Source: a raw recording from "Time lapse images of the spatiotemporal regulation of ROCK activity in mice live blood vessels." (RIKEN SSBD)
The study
Subcutaneous arterioles of living mice were imaged by two-photon microscopy before and after focal laser ablation, used as a model of vasospasm. Mice carried a FRET biosensor for ROCK, ERK or PKA, or a calcium sensor in smooth muscle; some received fasudil, hexamethonium, atropine or PBS.

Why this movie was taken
It is one of a set of ablation trials in control and drug-treated mice. This mouse was given hexamethonium, a ganglionic nicotinic receptor blocker, presumably before recording; the dose is unknown. Only the baseline part seems to have been deposited (inferred from name and length), so no ablation is shown. Grey is the sum of two near-identical emission channels, probably a widely expressed FRET biosensor (label not recorded); it shows structure, not enzyme activity. Single panel, one optical plane, 50 frames 0.56 s apart, 0 to 28 s; 0.349 µm per pixel, field 179 x 89 µm. Offset subtracted, spatially smoothed, fixed contrast (gamma 0.7), with no motion or focus correction, so focus or stage position may shift. Oblique streaks in the lumen are probably blood cells moving during the scan.

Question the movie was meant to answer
Before any ablation, do the arteriole's width, wall and surroundings change over 28 s in a hexamethonium-treated mouse, and can any change be told apart from focus or stage movement?

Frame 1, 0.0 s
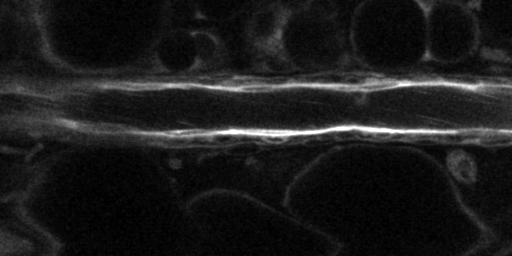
This arteriole sets the blood supply to the subcutaneous fat by adjusting its own bore. Endothelium lines the lumen, smooth muscle wraps around it, and a thin adventitia carries sympathetic fibres. In arterioles generally, calcium entry activates myosin light-chain kinase, while ROCK inhibits myosin phosphatase and so sustains contraction; pressure and sympathetic noradrenaline add to tone, and endothelial nitric oxide opposes it. Hexamethonium blocks transmission in autonomic ganglia, so sympathetic drive should be reduced, leaving mainly the wall's intrinsic tone. The trial presumably asks whether injury-induced spasm needs that nerve route; this stretch supplies the resting reference.

The vessel is open and evenly calibrated, with a lumen of roughly 14 µm and no local constriction. The bright, gently undulating inner line on each side is probably endothelium and inner wall, with thinner outer layers likely smooth muscle and adventitia. Oblique streaks in the lumen suggest that blood is flowing. Adipocytes flank the vessel, their lipid droplets dark and their thin cytoplasm forming rims; the small ring beside one is possibly a capillary in cross-section. At one end the wall blurs, probably where the vessel leaves the focal plane, so width is best judged along the sharp middle. One frame cannot reveal tone or ROCK activity.

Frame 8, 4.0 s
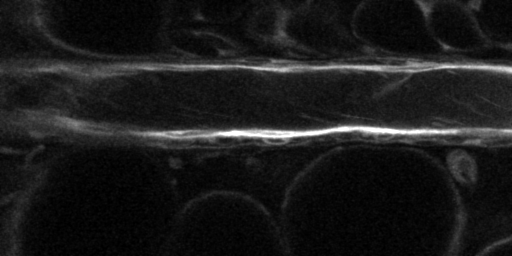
The arteriole most likely keeps its resting bore, and the apparent dilation at 4.0 s is tissue displacement caught during the scan. The opposite walls still stand at their original spacing at 3.4 s, then seem about 6 µm further apart one frame later, while the wall on the small ring's side holds its place. Smooth muscle relaxation usually takes seconds and would not also skew the neighbouring adipocytes. Here their outlines and the widened stretch of lumen deform together, and a small body fixed to the inner wall, possibly an adherent leukocyte or an endothelial bulge, is drawn into an oblique strand.

The same movement can also mimic constriction. At 1.7 s the ring-side wall sits about 5 µm inward and the lumen reads near 9 µm, with the fat beyond it sheared, yet the bore is back near 14 µm by 2.3 s. Other distortions smear the opposite wall at 1.1 s and bend adipocytes at 2.3 and 3.4 s. If the scan runs across the vessel line by line, these recur about every 0.7 s, which fits an anaesthetised mouse's breathing (75–97 per minute in PMC4858227). Blood streaks keep changing, so flow probably continues. Scans that catch the vessel undisturbed show stable tone.

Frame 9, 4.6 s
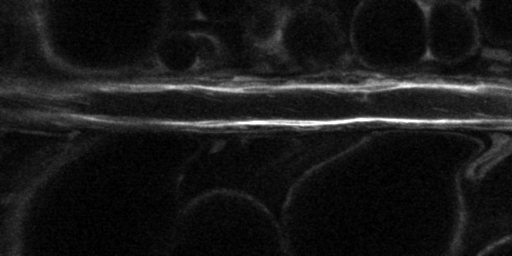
The arteriole most likely has not constricted, although its lumen now reads about 10 µm, roughly half the 4.0 s value and below the resting 14 µm. Smooth muscle would have to halve the bore within 0.56 s, far faster than the phosphorylation-driven contraction known in arterioles, and the similar narrow reading at 1.7 s had reversed one frame later. The adipocytes on the small body's side have regained their rounded outlines, and the body has shrunk from an oblique strand to a short stub. Meanwhile the tissue just beyond the opposite wall is sheared: the adipocyte border slants and the small ring, possibly a capillary, is drawn into a bent band, while adipocyte edges further from the vessel hold still.

The distortion has therefore moved across the vessel, as expected if a displacement recurring about every 0.7 s meets a later part of each scan; breathing remains the likely cause. Because the neighbouring tissue is distorted, this narrow reading is not a reliable measure of tone, and a small real change cannot be excluded.

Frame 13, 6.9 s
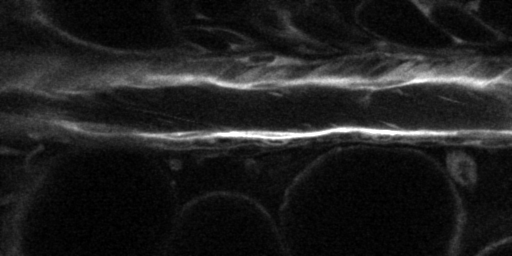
The arteriole keeps its resting bore: the lumen is already back near 13–14 µm at 5.1 s, one frame after the narrow reading, and holds at 5.7 and 6.3 s. This supports reading the 4.6 s value as displacement, because real constriction would be unlikely to reverse so quickly.

The disturbance passes on to the ring-side adipocytes and the small ring at 5.1 s and to the field's far edge at 5.7 s, where a single movement runs on into the start of the next scan and bends the adipocytes on the small body's side at 6.3 s. The next one reaches the wall on that side at 6.9 s. One tissue movement about every 0.7 s, met progressively later in each line-by-line scan, explains this order and strengthens the breathing interpretation. The oblique bands now outside that wall are probably smooth muscle and other outer layers drawn out by the movement, not wall thickening, since the opposite wall is unchanged. Changing blood streaks suggest continued flow.

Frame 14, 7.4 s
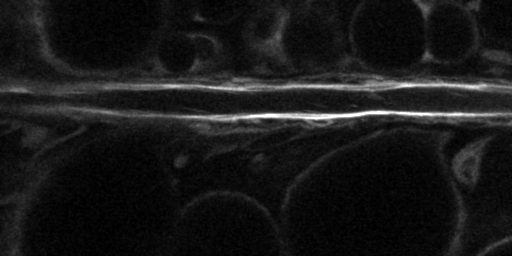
The arteriole probably has not constricted, although its lumen drops from about 14–15 µm at 6.9 s to roughly 8 µm. Losing over 40% of the bore in one frame is too fast for smooth muscle, and the tissue deforms with it. The wall bearing the small body stays put while the ring-side wall lies about 6 µm closer to it. The adipocyte beyond is drawn into a slanting shoulder and the small ring, possibly a capillary, is stretched, yet adipocyte edges further out do not move.

The adipocytes on the small body's side have rounded up again, and the oblique bands outside that wall have collapsed into a thin layer, which supports shear over thickening. The 4.6 s pattern has returned five frames later. Four movements in that time would give about 0.7 s each, consistent with the proposed breathing. The repeat of wide then narrow readings argues against vasospasm, but this narrow width still cannot measure tone.

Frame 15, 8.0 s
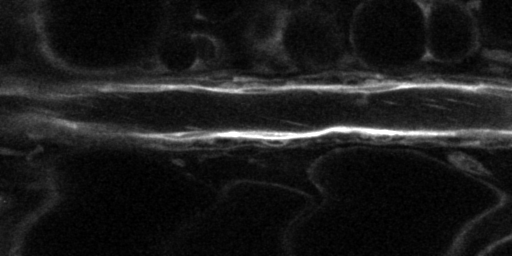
The arteriole is back at its resting bore of about 14 µm, so the narrow 7.4 s reading was almost certainly displacement rather than constriction. The ring-side wall shows this best: a small loop in its outer layers and a bend in its inner line have both slid roughly 13–15 µm along the vessel as the wall moved about 6 µm outward, while the opposite wall stayed put. Smooth muscle encircling the vessel narrows the bore when it shortens; it would not carry one wall lengthwise past the other. The tissue movement is therefore oblique, and largely along the vessel.

That movement now distorts the ring-side adipocytes, whose rounded borders fold into sharp kinks, and the small ring, possibly a capillary, looks flattened. This repeats the 5.1 s stage, consistent with breathing meeting the scan later. The small body on the inner wall looks compact again, and oblique lumen streaks suggest continuing flow. Resting tone appears unchanged.

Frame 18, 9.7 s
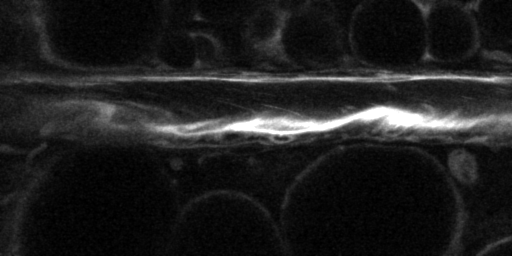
The arteriole keeps its resting bore at 8.6 and 9.1 s, with both walls crisp and evenly spaced, so smooth muscle tone appears steady. At 9.7 s the ring-side inner wall seems to swell inward, cutting the lumen to about 8 µm at its crest, while the opposite wall thins and shifts roughly 3 µm outward. Contraction should thicken the wall around its circumference, not thicken one side and thin the other in a single frame. The bright crest has also slid about 12 µm along the vessel, yet the loop in the outer layers just beyond it has barely moved.

Tissue displacement therefore best explains the change, compressing one wall and stretching the other within the scan; a shift within the image plane is enough for this, so no focus change need be assumed. The disturbance ran through the ring-side adipocytes, then those on the small body's side, then the vessel, as in the previous cycle, consistent with breathing. Both adipocyte groups are rounded again. Lumen streaks suggest continued flow, and nothing here indicates vasospasm.

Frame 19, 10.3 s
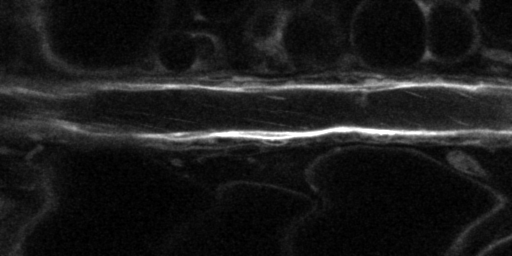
The arteriole returns to its resting bore of about 14 µm, so the one-sided swelling at 9.7 s was tissue displacement, not contraction. The swollen wall is again a thin line. Its crest has slid back about 13 µm along the vessel, and the opposite wall has come back about 3 µm inward with its outer layers visible again. Smooth muscle would be unlikely to contract and relax fully within 0.56 s, or to shift its wall lengthwise.

The disturbance has moved on to the ring-side adipocytes, whose round borders fold into sharp kinks while the cells on the opposite side keep their shape. This stage came at 8.0 s, four frames ago; three movements in that time give about 0.76 s each, so the rhythm varies slightly, as breathing would. A mouse heartbeat is usually several times faster.

The small body still projects from the same stretch of inner wall, so it is probably attached. Sharp parallel lumen streaks suggest continued flow, with resting tone unchanged.

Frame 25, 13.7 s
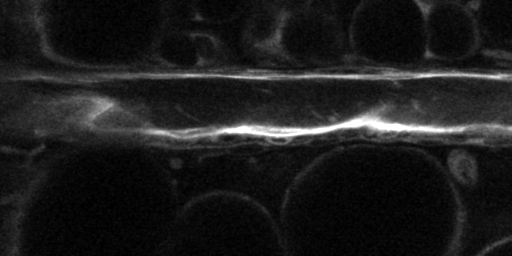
The arteriole keeps its resting bore to 13.1 s, so its smooth muscle shows no sustained contraction or relaxation. The fat and outer wall on the small body's side are sheared at 11.4 s with the bore unchanged. A brief narrowing of about 2 µm at 12.0 s, with the ring-side wall thinned and the adipocytes beside it sheared, is gone at 12.6 s.

At 13.7 s the wall bearing the small body thins and sits about 4 µm outward, while the ring-side wall brightens into a crest with oblique wisps entering the lumen. Adipocytes on both sides stay round and the ring-side outer layers hold still. This resembles 9.7 s and is probably another displacement caught mid-vessel, not dilation or a wall tear; movement within the image plane also accounts for the bright fold at the blurred end. The small body is a faint oblique stub about 12 µm along the wall, displaced rather than detached.

Distortion at the field's end at 12.6 s and its start at 13.1 s is probably one movement spanning two scans. Counted that way, the interval is nearer 0.8 s than 0.7 s, still compatible with anaesthetised breathing, and a scan such as 10.9 s can escape entirely.

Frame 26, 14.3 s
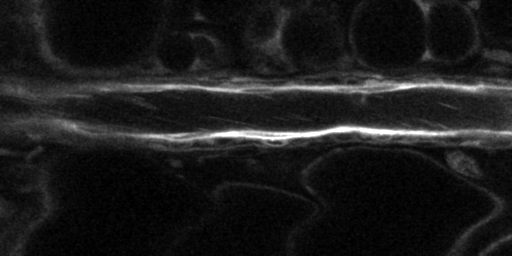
The arteriole is back at its resting bore of about 14 µm, so the wide reading at 13.7 s was tissue displacement, not dilation. The wall that had moved outward has returned about 4 µm inward and its outer layers are visible again. The ring-side wall's crest has flattened and slid back roughly 7–8 µm along the vessel, while the outer loop beneath it has hardly moved. The wisps in the lumen and the fold at the blurred end are gone, which argues against a tear.

The small body has returned from its displaced position to its usual place on the inner wall, so it is probably attached.

The ring-side adipocytes are kinked and the small ring flattened, while the opposite adipocytes stay round. This repeats the 9.7 to 10.3 s sequence 4.0 s later; five movements would give 0.8 s each, compatible with breathing. Sharp lumen streaks suggest continued flow, with no sign of altered tone.

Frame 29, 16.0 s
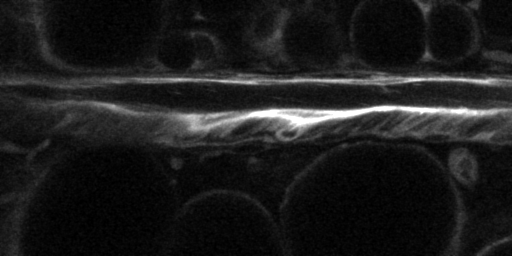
The arteriole holds its resting bore of about 13–14 µm through 14.9 and 15.4 s, so its smooth muscle shows no measurable change in tone. The narrowing to roughly 9 µm at 16.0 s is most likely tissue displacement. The ring-side inner wall has moved about 7 µm inward and its crest has slid about 14 µm along the vessel, while the loop beneath moved only about 3–4 µm. Meanwhile the opposite wall thinned and sat about 2 µm outward, and adipocytes on both sides stayed round. Circumferential contraction should not pull one wall inward while the other moves out.

The oblique bands under the ring-side wall suggest outer layers, possibly smooth muscle, drawn out by shear rather than thickened within one frame. The small body is a faint stub displaced along the wall, so it is probably still attached.

The disturbance kinked the ring-side adipocytes at 14.3 s, spared the 14.9 s scan, then distorted the opposite adipocytes and finally the vessel. Intervals of 0.7–0.8 s still fit breathing.

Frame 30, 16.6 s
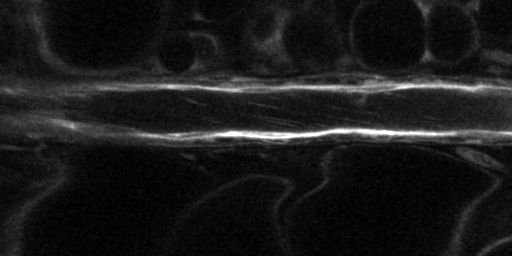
The arteriole is back at its resting bore of about 14 µm, so the narrow 16.0 s reading was displacement, not contraction. Both walls reversed within one frame: the ring-side inner wall returned about 8 µm outward with its crest sliding back roughly 14 µm, and the opposite wall came in about 2–3 µm, its outer layers visible again.

The oblique bands have collapsed into a thin sheath, and the loop, open at 16.0 s, is now a flattened sliver in that sheath. Both were probably drawn out across the wall by the moving scan, so neither indicates smooth muscle thickening. The small body is back at its usual site on the inner wall, supporting attachment.

The ring-side adipocytes are kinked and the small ring flattened, as at 8.0, 10.3 and 14.3 s. Eleven movements over those 8.6 s would average 0.78 s, about 77 per minute, plausible for anaesthetised breathing. Long streaks in the lumen suggest continued flow, with resting tone apparently unchanged.

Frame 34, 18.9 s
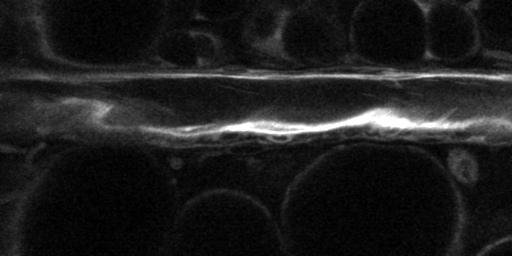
The arteriole holds its resting bore of about 13–14 µm through 17.1, 17.7 and 18.3 s, so its smooth muscle shows no measurable vasomotor response. At 18.9 s the ring-side wall bulges inward, leaving roughly 10 µm at its crest, but the opposite wall thins and shifts about 4 µm outward. The crest has slid about 9 µm along the vessel while the loop beneath it stays put and adipocytes on both sides remain rounded: displacement again, not contraction. The fold at the blurred end and oblique wisps in the lumen recall 13.7 s, where they proved reversible. The small body is a faint stub about 12 µm along, probably still attached.

The movement met the ring-side adipocytes at 16.6 and again at 17.1 s, missed the 17.7 s scan, sheared the opposite adipocytes at 18.3 s, then reached the vessel. These intervals are nearer 0.7 s, so the rhythm has quickened slightly from the 0.8 s seen between 10 and 14 s; breathing still fits.

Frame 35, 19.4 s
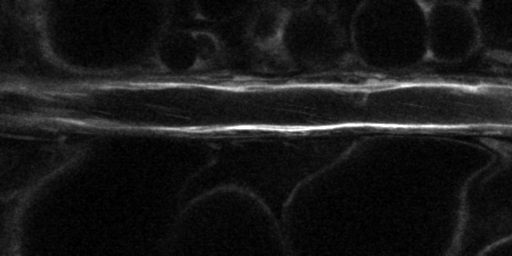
The arteriole's 18.9 s bulge was tissue displacement, not contraction, and the vessel is nearly back at rest: the lumen reads about 12 µm because the ring-side wall still sits about 1.5 µm inward with its outer layers compressed. The opposite wall has come back about 4 µm inward, while the ring-side crest has flattened into a thin line and slid roughly 6 µm back along the vessel. The lumen wisps and the fold at the blurred end have vanished for the second time, which makes a tear unlikely.

The small body stands at its usual inner-wall site again, about 11 µm from its displaced position, so it is probably attached. Just outside that wall, low rounded profiles have reappeared; they may be smooth muscle cells cut across, as expected of cells encircling the vessel.

The next movement is passing from the ring-side wall into the adipocytes beyond, slanting their borders and drawing out the small ring, while the opposite adipocytes stay round. Four movements since the similar stage at 16.6 s would give 0.7 s each, still compatible with breathing. The small residual narrowing is therefore probably displacement too. Lumen streaks suggest continued flow, with no sign of altered tone.

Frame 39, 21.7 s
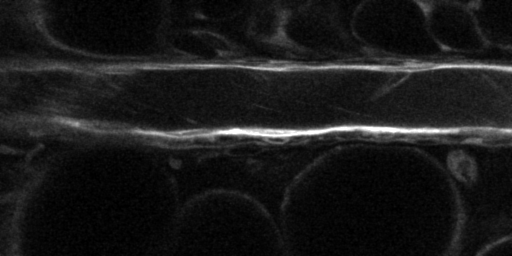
The arteriole most likely keeps its resting bore of about 14 µm, steady through 20.0, 20.6 and 21.1 s. The roughly 20 µm lumen at 21.7 s is tissue displacement rather than dilation. The wall on the small body's side has jumped about 6–7 µm outward in one frame, its outer layers squeezed thin and the adipocytes beyond it sheared, while the opposite wall, its loose sheath and the small ring stay unchanged. Smooth muscle relaxing around the circumference should move both walls.

The small body is again drawn into an oblique strand displaced along the vessel, repeating 4.0 s. At 20.6 s it looked like a hollow, rounded profile a few micrometres wide at its usual site, fitting an attached cell or endothelial bulge. Lumen streaks suggest continued flow.

The movement reached the ring-side adipocytes at 20.0 s and the opposite ones at 21.1 s, still fitting breathing near 0.7 s.

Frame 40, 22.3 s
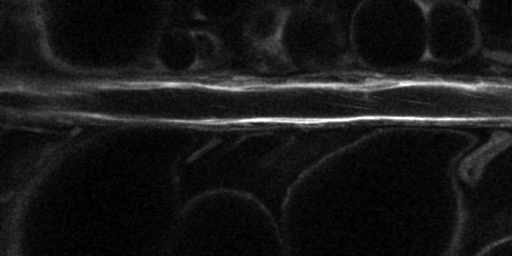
The arteriole most likely has not constricted, although its lumen falls from about 20 to 10 µm in one frame. Two separate displacements make up that drop. The wall bearing the small body has settled about 6–7 µm back to its resting place, its outer layers reopened and the adipocytes beyond it round. The ring-side wall, still unmoved at 21.7 s, now sits about 4 µm inward. Its crest, and apparently the small loop outside it, have slid roughly 8–10 µm along the vessel, which circumferential shortening would not do.

The neighbouring ring-side adipocyte borders slant and the small ring, possibly a capillary, is drawn into a bent band, while adipocyte edges further out hold still. This repeats the 4.0 to 4.6 s wide-then-narrow sequence, so breathing-like movement meeting a later part of the scan remains the best explanation. The small body is again a short stub at its usual site, supporting attachment, and lumen streaks suggest continued flow. With tissue distorted, this width cannot measure tone.

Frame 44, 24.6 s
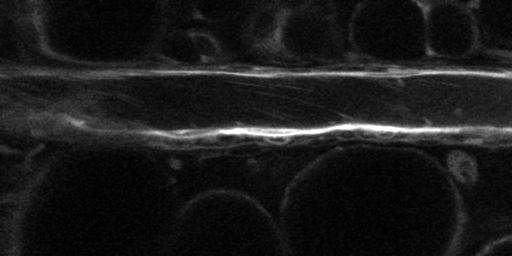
The arteriole keeps its resting bore of about 14 µm at 22.9, 23.4 and 24.0 s, so the narrow 22.3 s reading has reversed as displacement would. The roughly 17–18 µm lumen at 24.6 s is probably displacement too, not dilation. The wall bearing the small body has moved about 4–5 µm outward within one frame, its outer layers compressed, while the ring-side wall is less than 1 µm from its place, slightly inward. Relaxing smooth muscle should move both walls outward.

The small body, a hollow pendant profile at 22.9 to 24.0 s, is now a faint stub about 13 µm along the vessel, probably still attached. A fainter fold at the blurred end and lumen wisps recall 13.7 and 18.9 s, which both reversed.

The disturbance kinked the ring-side adipocytes and flattened the small ring at 22.9 s, missed almost all of the 23.4 s scan, bent the opposite adipocytes at 24.0 s, then reached the vessel. This repeats the 17.1 to 18.9 s order, with intervals near 0.7 s that still fit breathing. Lumen streaks suggest continued flow.

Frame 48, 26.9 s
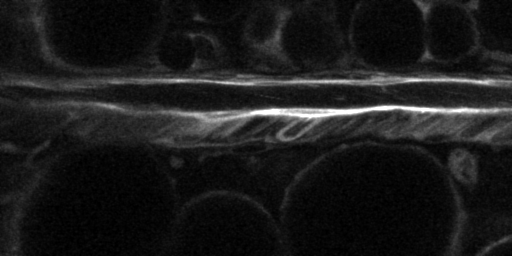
The arteriole holds its resting bore of about 14 µm at 25.1, 25.7 and 26.3 s, so the wide 24.6 s reading was displacement. The fall to roughly 8 µm at 26.9 s is most likely displacement too. The ring-side inner wall has jumped about 8 µm inward in one frame and its crest has slid about 15 µm along the vessel, yet the wall's outer border stays against the resting, rounded adipocytes. Constriction should draw that border inward as well.

Instead, the layers between are drawn into oblique bands, and the loop becomes a long hairpin, its outer end nearly in place and its inner end dragged with the wall. These bands, possibly smooth muscle, repeat the 16.0 s pattern, which reversed in one frame. The small body is a faint displaced stub.

Movement kinked the ring-side adipocytes at 25.1 s, spared 25.7 s, then sheared the opposite adipocytes at 26.3 s, still fitting breathing near 0.8 s. So far, undistorted frames show no measurable vasomotion under hexamethonium, though a change of a few tenths of a micrometre could be missed.

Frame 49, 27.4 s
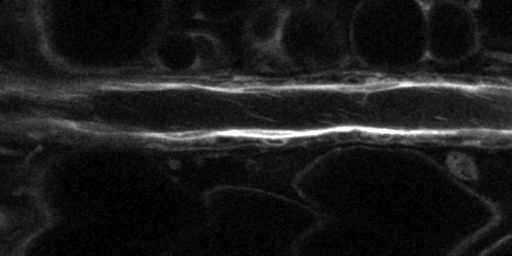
The arteriole is back at its resting bore of about 13–14 µm, so the narrow 26.9 s reading was displacement, not constriction. The ring-side inner wall has returned about 7 µm outward and its crest has slid back roughly 15 µm along the vessel, while the opposite wall came about 2 µm inward. The oblique bands have collapsed into a thin sheath and the hairpin is again a shallow loop beneath the wall, so no thickening of smooth muscle occurred. The small body hangs at its usual inner-wall site, probably attached.

The ring-side adipocytes are now kinked and the small ring tilted. Three movements since 25.1 s would give about 0.8 s each, consistent with breathing.

So far every abrupt width change has reversed, with sheared tissue, and the bore has returned near 14 µm. In other work hexamethonium abolished the vasomotion of ear arterioles in conscious mice, but vasomotion was already rare under anaesthesia (PMC4188025). Its absence here therefore cannot be credited to the drug, and changes slower than the recording could be missed.

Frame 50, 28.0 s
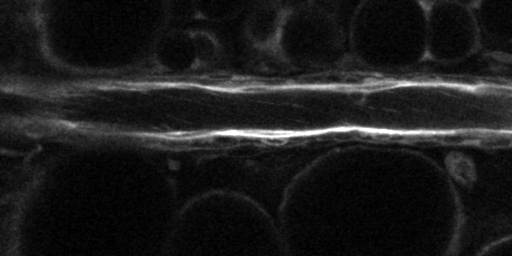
The arteriole's tone is unchanged in this last frame. Both walls stand where they were at 27.4 s, the lumen is still about 14 µm, and the outer layers and shallow loop beneath the ring-side wall keep their form. What changed is the fat beside it: the kinked ring-side adipocytes are smoothly rounded again, with the sharpest corner back by roughly 13 µm along the vessel. A lipid-filled cell is unlikely to have been folded and restored so fast, so the kink was probably tissue movement caught partway through that scan.

This scan falls between movements, much as at 25.7 s, which fits breathing. The small ring is rounder with a darker centre, fitting a capillary without proving it. The small body remains at its inner-wall site, and long parallel lumen streaks suggest continued flow.

The undistorted bore has stayed near 13.7 µm throughout, with no trend larger than a few tenths of a micrometre, so the baseline tone was stable over these 28 s.

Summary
An arteriole regulates local blood supply by setting its bore. Smooth muscle contracts through myosin phosphorylation, ROCK sustains contraction in arterioles generally, and sympathetic nerves and endothelium adjust tone. Hexamethonium should reduce the sympathetic part, although this movie shows no direct sign of its action.

The arteriole kept a lumen of about 14 µm (mean 13.7 µm) in undistorted frames from 0.0 to 28.0 s, and its outer layers showed no lasting thickening. Brief wide readings (4.0, 13.7, 21.7, 24.6 s) and narrow ones (1.7, 4.6, 7.4, 9.7, 12.0, 16.0, 19.4, 22.3, 26.9 s) came with walls or fat sheared along the vessel, and all reversed within about a second. Smooth muscle is unlikely to act that fast or move one wall alone. The tissue shifted 38 times, on average every 0.74 s (about 81 per minute), for roughly 0.2 s each time. This is most likely breathing, which runs at 75–97 per minute in anaesthetised or sedated mice (PMC4858227), and each line-by-line scan caught it at a different place. Lumen streaks changed from frame to frame and sloped one way, which suggests that blood kept flowing in one direction.

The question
The movie answers this largely. The arteriole's resting bore, wall and neighbouring adipocytes look alike at the start and at 28.0 s, apart from the field's far edge, which was caught mid-movement at 0.0 s. No sustained vasomotor response is measurable, and a lasting change above about half a micrometre should have shown. The abrupt changes can be separated from tone with good confidence. At 21.7 s one wall moves outward alone, and at 16.0 and 26.9 s the inner wall moves while the adipocytes beyond stay round. At 8.0 s the fat kinks while the bore is normal. A shift of the whole tissue within the image plane, read line by line, accounts for the wide and narrow readings, the bright crests, the oblique bands and the fold at the blurred end, so no focus change is needed. Smaller changes, slower vasomotion and small depth shifts cannot be excluded from one plane over 28 s. For contrast, an untreated arteriole in another movie of the dataset, imaged after ablation, had both walls drawn inward and stayed narrow for more than ten seconds. Its bore before ablation was also steady, so stability here cannot be credited to hexamethonium.

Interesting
1. The inner wall carries a small body that stays at one site (0.0, 8.0, 28.0 s) and is smeared or displaced only during movement. At 20.6 s it is hollow, a few micrometres wide. Attachment is very likely, but its identity is uncertain: it could be an adherent leukocyte or an endothelial bulge. Labelling leukocytes and endothelium, with a z-stack and longer recording, would separate these.

2. The outer wall shows low rounded profiles, clearest at rest, which may be smooth muscle cells cut across. Confidence is moderate. In the untreated arteriole, similar hollow profiles looked deeper and rounder while the vessel was constricted and flatter after it reopened, as contracting cells might. A smooth muscle reporter would test this and show whether their shape tracks tone.

3. The tissue moves rhythmically, mostly along the vessel, by about 14 µm along and 7 µm across at each peak. Breathing is fairly likely, but unproven, since no respiratory trace is recorded. Fat on both sides and both walls shift by similar amounts, so the tissue probably moves as a block and mainly biases width and FRET measurements; a small strain on the wall, which could affect mechanosensitive signalling, is not excluded. Respiratory gating, faster scans and a rotated scan direction would test this.

